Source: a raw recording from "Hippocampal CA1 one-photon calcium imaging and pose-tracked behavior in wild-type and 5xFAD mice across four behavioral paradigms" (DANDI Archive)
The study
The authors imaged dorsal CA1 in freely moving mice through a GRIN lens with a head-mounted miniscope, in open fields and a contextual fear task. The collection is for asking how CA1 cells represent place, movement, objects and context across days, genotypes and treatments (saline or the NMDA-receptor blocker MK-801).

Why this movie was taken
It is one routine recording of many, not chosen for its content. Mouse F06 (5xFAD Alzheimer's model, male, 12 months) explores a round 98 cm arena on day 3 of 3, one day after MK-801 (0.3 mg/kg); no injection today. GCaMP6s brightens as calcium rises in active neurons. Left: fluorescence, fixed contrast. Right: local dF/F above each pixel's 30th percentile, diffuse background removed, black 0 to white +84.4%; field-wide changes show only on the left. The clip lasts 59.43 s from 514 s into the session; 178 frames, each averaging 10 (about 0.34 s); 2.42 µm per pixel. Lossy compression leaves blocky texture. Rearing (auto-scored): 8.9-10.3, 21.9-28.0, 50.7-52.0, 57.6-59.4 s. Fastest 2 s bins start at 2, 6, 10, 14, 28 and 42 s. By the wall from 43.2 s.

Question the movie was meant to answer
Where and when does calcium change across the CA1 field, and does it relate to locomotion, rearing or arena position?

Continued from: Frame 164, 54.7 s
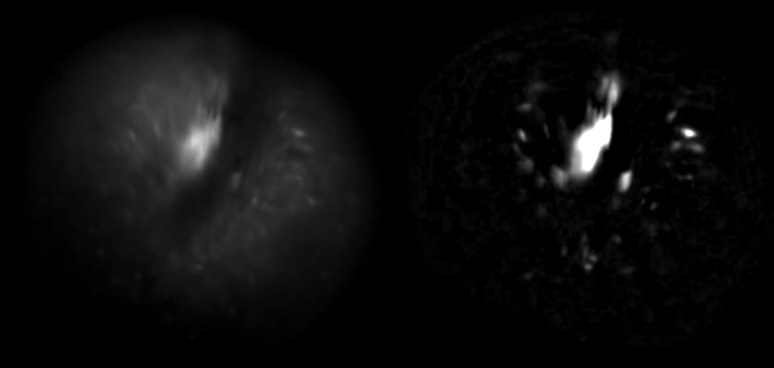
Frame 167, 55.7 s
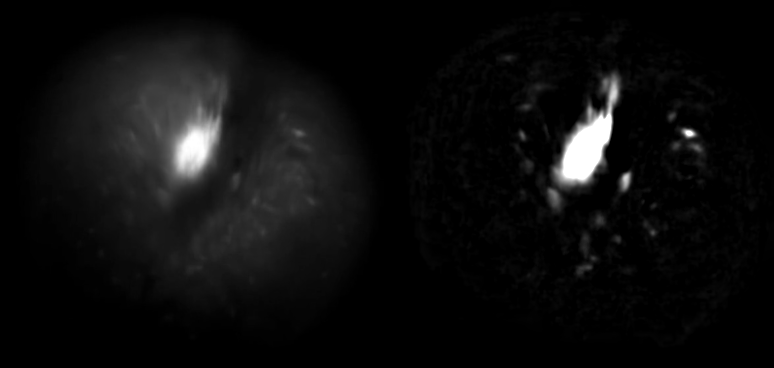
CA1's local surge keeps building, intensifying and spreading at a slowing pace. Raw fluorescence still climbs at 55.7 s, after its brightest pixels clip from 55.4 s. The zone beyond the display limit doubles in area within the second, extending about 40 µm toward its outer flank and 20 µm toward its lower end, with smaller gains in each frame. Continued spiking with recruitment of neighbouring cells and dendrites is likely, although light scattered from a brightening core also enlarges its apparent edge. This later spread, only tens of µm per second, no longer argues against astrocytes by speed; that case rests on the abrupt onset.

A separate patch emerges beyond the lower end by 55.4 s and persists, perhaps another recruited cell. The margin neuron and the upper-end cell across the band stay bright without joining a shared rise, so the excitation remains local. Hyperexcitability is known in amyloid models, but this does not look like a seizure sweeping the field.

The surge grows without fast running and well before the rear at 57.6 s.

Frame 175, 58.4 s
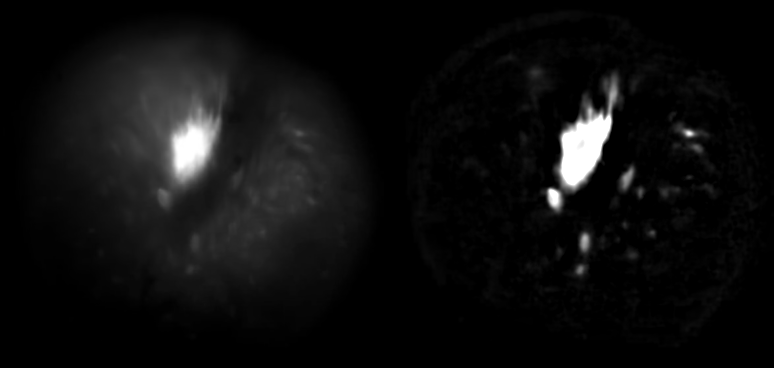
CA1's local surge now sustains high calcium more than four seconds after its abrupt onset. The zone beyond the display limit stops lengthening and broadens only slightly after 56.7 s, while raw fluorescence peaks near 57.1 s and then eases a little. Persistent spiking in overlapping cells is likely, although slow GCaMP6s decay helps hold the level. The small hollow in the core from 56.4 s, mostly filled by 58.1 s, probably reflects clipping of the brightest raw signal, not cells falling silent.

The patch beyond the lower end strengthens by 56.7 s and exceeds the display limit by 57.4 s as a compact source, supporting its recruitment as a separate neuron or a few neighbours. Farther down, two faint signals become brighter and more compact by 58.1 s, while the margin neuron wanes.

The patch's rise precedes the rear at 57.6 s, so rearing did not start it. The two lower signals brighten around or after rear onset; rearing or a slight focus shift could contribute.

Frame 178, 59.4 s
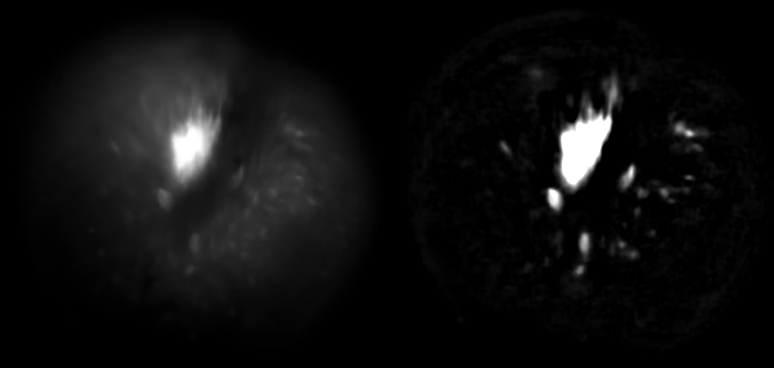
CA1's local surge holds a plateau to the end of the clip, over five seconds after its abrupt onset, while small groups of neurons elsewhere keep changing. Its outline and the compact source beyond its lower end barely change, which fits continued spiking in cells already recruited, with slow GCaMP6s decay helping. The core's hollow reopens at 58.8-59.1 s and closes by 59.4 s as raw fluorescence eases; clipping hides how calcium changes at the very centre.

An elongated cell or process appears about 140 µm out on the surge's outer flank at 58.8 s, also in raw fluorescence, then weakens slightly. The margin neuron recovers, probably through renewed spiking. Across the band, several small signals strengthen together at 58.8 s as the upper-end cell dims; shared input is possible, but so is a slight focus shift.

All this falls within the rear (57.6-59.4 s), which could contribute to the small gains. Raw fluorescence across the field also rises by roughly a tenth around 59 s without fast running, so such diffuse gains are not exclusive to runs. The surge began beforehand, and the earlier large event also started without rearing, so neither surge needs it.

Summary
CA1 pyramidal neurons fire when excitatory input overcomes local inhibition, and GCaMP6s reports the resulting calcium entry with a slow fade. Here small sets of cells took turns on both sides of a dark, probably vascular band. Two neighbours about 40 µm apart rose in sequence at 13.4-14.8 s, some cells stayed active for seconds (35-40 s), and many sites brightened at 40.3-41.6 s, perhaps helped by a focus shift. Beneath this turnover, diffuse fluorescence across the field rose and fell with running.

Two much larger local surges stood out on one side of the band. The first built from about 5 s, extended toward the lower end until about 10.4 s, broke into strands, then decayed. The second began abruptly at 53-54 s, enlarged within seconds and held a plateau to the end at 59.4 s. Both probably reflect overlapping cells and dendrites firing together. Astrocyte calcium is harder to exclude for the slower first surge, since the CAG promoter is not neuron-specific. Neither swept the field.

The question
The movie answers this partly. Dispersed turnover (0.0, 25.2 and 48.0 s) and two local surges (10.4 and 59.4 s) are clear at coarse scale. Locomotion does relate to the diffuse signal: raw fluorescence away from the surges rose in all six fast bins, most at 28-30 and 42-44 s (about 13-37%), lagging speed by about 0.7 s (r = 0.61). A similar relation appears in two wild-type recordings, but it is weak in this mouse's slower day-1 recording. Brain movement or blood absorption could contribute. Running did not decide which cells fired, and the surges do not follow behaviour: the first started before the 6 s fast bin and the 8.9 s rear, in the centre zone; the second came over a second after the 50.7-52.0 s rear, by the wall, without fast running. Rearing showed no consistent effect. Only coarse zones are known, so place coding is untested.

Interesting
First, the surge site recurs. The two surges overlap partly, with centres roughly 80 µm apart, and this mouse's day-1 recording, before any MK-801 in this series, shows a surge covering almost the same outline as the second one while the mouse barely moved. I am confident the site recurs, so MK-801 is not needed, but unsure why. A disinhibited patch is possible; so are the confined, plateau-like calcium waves seen in CA1 after viral indicator expression (PMC11265795), though those progressed more slowly. Wild-type recordings over longer times, local field potentials, plaque staining and weaker or sparser indicator expression could test it.

Second, the compact source just beyond the second surge lies about 15 µm from the source active at 18-25 s without a surge, and a compact source joined the day-1 surge there too. If it is one neuron, it can fire alone and also join the surge. My confidence is moderate, since a neighbour could explain the match. Motion-corrected cell tracking could decide.

Third, nearby cells sometimes rose together or in quick sequence, as at 13.4-14.8 and 29-31 s, suggesting shared input. Confidence is low, because blur and focus shifts can imitate co-activity. Demixed traces tested against time-shuffled data, with two-photon imaging as a check, would help.

